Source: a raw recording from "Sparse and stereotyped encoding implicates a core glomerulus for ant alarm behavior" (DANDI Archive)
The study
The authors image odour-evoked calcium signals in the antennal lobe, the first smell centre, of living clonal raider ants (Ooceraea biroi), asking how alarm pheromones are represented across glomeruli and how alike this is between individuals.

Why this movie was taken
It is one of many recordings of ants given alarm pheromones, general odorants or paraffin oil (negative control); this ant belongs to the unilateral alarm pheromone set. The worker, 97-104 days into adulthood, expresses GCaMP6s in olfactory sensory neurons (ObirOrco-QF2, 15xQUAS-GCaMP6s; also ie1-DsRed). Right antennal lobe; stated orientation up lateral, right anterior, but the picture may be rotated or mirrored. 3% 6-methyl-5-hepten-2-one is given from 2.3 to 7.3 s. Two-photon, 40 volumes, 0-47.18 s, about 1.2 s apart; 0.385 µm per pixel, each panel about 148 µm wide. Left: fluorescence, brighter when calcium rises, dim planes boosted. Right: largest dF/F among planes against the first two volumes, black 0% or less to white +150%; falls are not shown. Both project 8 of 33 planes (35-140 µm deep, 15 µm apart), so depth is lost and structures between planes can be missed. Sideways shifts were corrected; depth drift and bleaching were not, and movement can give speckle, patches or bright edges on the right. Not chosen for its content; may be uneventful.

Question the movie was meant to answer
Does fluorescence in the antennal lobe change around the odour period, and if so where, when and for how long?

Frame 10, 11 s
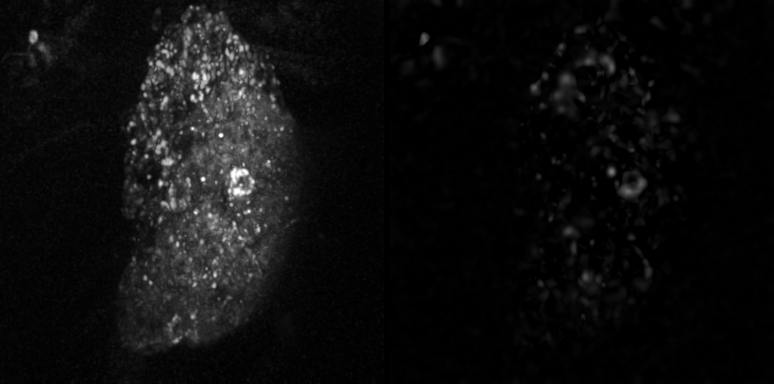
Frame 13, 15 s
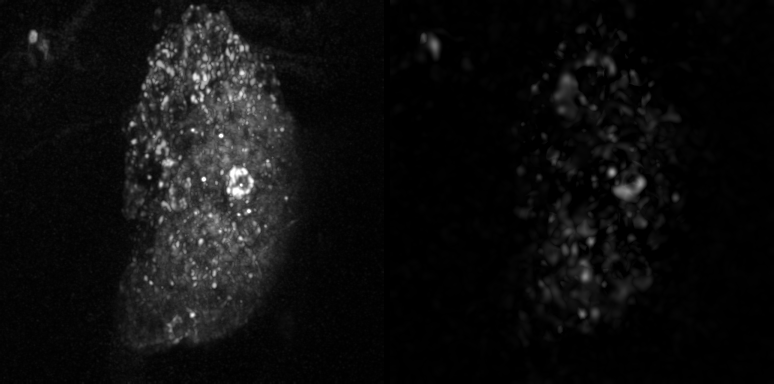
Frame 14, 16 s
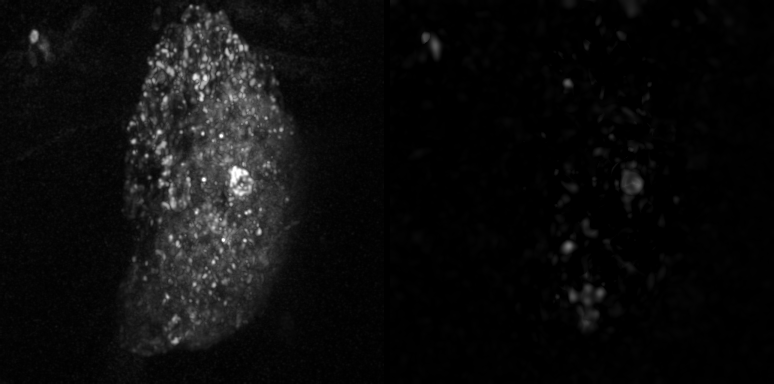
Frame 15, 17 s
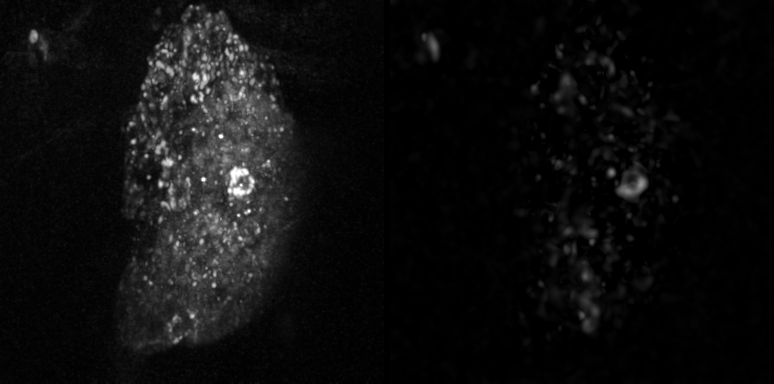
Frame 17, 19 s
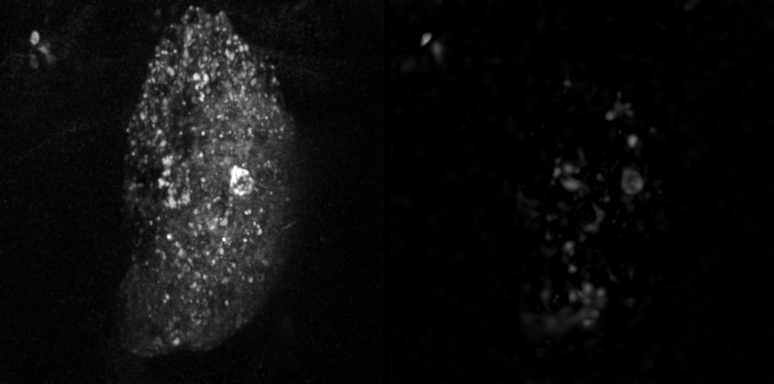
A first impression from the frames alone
One glomerulus rises slowly and shows no clear decay for about 40 s after a 5 s odour pulse. Seen: a faint dF/F arc at about 6-8 s, a complete ring by 10 s, a plateau by about 15-17 s, and a signal still present at 47 s. It survives the volumes where surrounding displacement signals nearly vanish (27 and 46 s). Known: GCaMP6s usually decays within seconds, so a real plateau needs continued calcium entry. Inference: persistent receptor-neuron firing, odour retained on the antenna or in the air line, or loss of presynaptic inhibition. A slow rise with no adaptation would make this a lasting alarm trace at the first synapse. The sparse single-glomerulus response may already be part of the study's results; the time course is the part worth a second look.

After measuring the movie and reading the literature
One smell centre stays lit after odour ends
In all four recordings (three ants) of a 5-second puff of one alarm scent, one spot in the ants' smell centre lit up and had not faded to half by 47 seconds, whereas the eight spots measured with another alarm scent all had; whether the nerve cells keep firing by themselves or the scent lingers is untested.

What was not tested comes first: no paraffin oil trial, odour measurement, spike recording or full-depth stack was available. The cause of the lasting signal is therefore inference.

What is seen is firm. After a 5 s puff of 6-methyl-5-hepten-2-one, one glomerulus brightens: +12% at 6 s, +58% at 14.5 s, +65% at 35 s, +55% at 47 s. Its surround dims slightly, and none of 1,936 regions of equal shape averages above +17%. Focus jitter dents the trace by up to a third at single frames. In 10 of 10 best texture-matched early/late pairs the ring is still 1.37-1.53 times brighter, but these reach only to about 21 s.

The lasting signal appears in 4 of 4 recordings of this odour, from three ants: no half-decay by 47 s, ending at 67-93% of peak. With 4-methyl-3-hexanol, in this ant at 48% and another at the same 3%, 8 of 8 sites fall to half, seven by 16-34 s and one at 39 s. That last site still held 40% of its peak. The repeat in the same ant has strong drift, and nulls were not run in the other two ants.

Could the picture-making produce it? The maximum over 8 planes, 15 um apart, can switch planes with drift, and the right panel keeps only rises. I therefore measured the left panel, but that is a maximum projection too. The unchanged ring pattern and the repeats make projection unlikely as the source, not as a contributor to amplitude.

Part of the late start is the rig: hexanol responses also begin mostly at 5-7 s, and the group's methods describe a delivery delay. The half-rise is nevertheless later here, 9.8-12.5 s against 6.9-8.5 s in six of eight hexanol sites; one of the other two, weak and noisy, overlaps at 11.2 s. No glomerulus was excited by both odours, so odour and glomerulus cannot be separated.

Slow rise with slow fall suggests that the ligand reaches and leaves the receptors slowly, at the antenna or because the air line holds it. Fly neurons lacking SNMP1 behave so. Reduced presynaptic inhibition is possible but would not alone delay the rise.

Prolonged receptor-axon calcium depending on odour and glomerulus is known in flies, and slower decline of another odour's response with age in this ant. The source paper could not be opened and may plot these traces. I rate this a repeatable observation, a new case of a known kind, with a plain delivery explanation still open.

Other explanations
1. Odour retained in the vial line or tubing (about 30%): gives slow onset and decay for one compound in every ant. Not excluded; hexanol clearing is only weak evidence, since compounds differ. 2. Weak presynaptic inhibition or slow calcium handling in this glomerulus (about 15%): explains lack of decay, not the later rise by itself; untested. 3. Movement, depth drift or baseline error as the main cause (about 5%): null regions, matched pairs to 21 s, stable ring pattern and repeats speak against it; but jitter dents the trace by up to a third, and after 21 s a depth contribution is not excluded. 4. Sensor slowness alone (<5%): hexanol signals up to +230% fall near baseline by about 45 s in the same ant, though those decays also take 20-34 s to half, so general slowness contributes to any trace here. 5. Spontaneous slow activity (<5%): 20% of peak is reached at 6.8-9.1 s in 4 of 4 recordings.

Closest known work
PMC5960692 (opened, passages), nearest in kind: fly receptor-axon calcium is on, off or prolonged depending on odour and glomerulus, with PID-checked pulses; most positive responses return to baseline within 20 s. New here: an ant, an alarm odour, over 30 s after the pulse, but without odour measurement. PMC11265976 (opened), nearest in animal: same line, sensor and laboratory; sparse alarm responses; 3-hexanone response in PGb declines more slowly in old ants. Its alarm odours are 4-methyl-3-heptanone and 4-methyl-3-heptanol; no 6-methyl-5-hepten-2-one time course found in the passages read. PMC4177743 (opened, passages): fly snmp1 mutants, delayed onset and almost no decline 20 s after cVA; same shape, but mutant and spikes. PMC6581506 (opened, passages): receptor-axon calcium sustained while odour is present. PMC4994068 (abstract only): presynaptic GABA receptors shape sustained responses. PMC9941220 (opened, passages): alarm behaviour of this ant; no imaging match found. What is left as new: the time course for this odour and glomerulus, if the unread source paper does not show it.

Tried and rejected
Saturation as cause of the plateau (unsaturated pixels agree). Lobe-wide brightening in the main movie (surround falls). Depth drift as main cause. Sensor-limited decay alone. A claim that hexanol suppresses this ring in the same ant: its ratio to the lobe fell about 20%, but this lies between the 1st and 5th percentile of null regions and was picked after seeing it, in a movie with strong focus change; not claimed. Matching glomeruli between ants: not attempted, so 'the same glomerulus in every ant' is not claimed. First timing script failed partway and was rewritten. Raw and lobe-normalised half-decay times for the same hexanol site differ by up to 9 s.

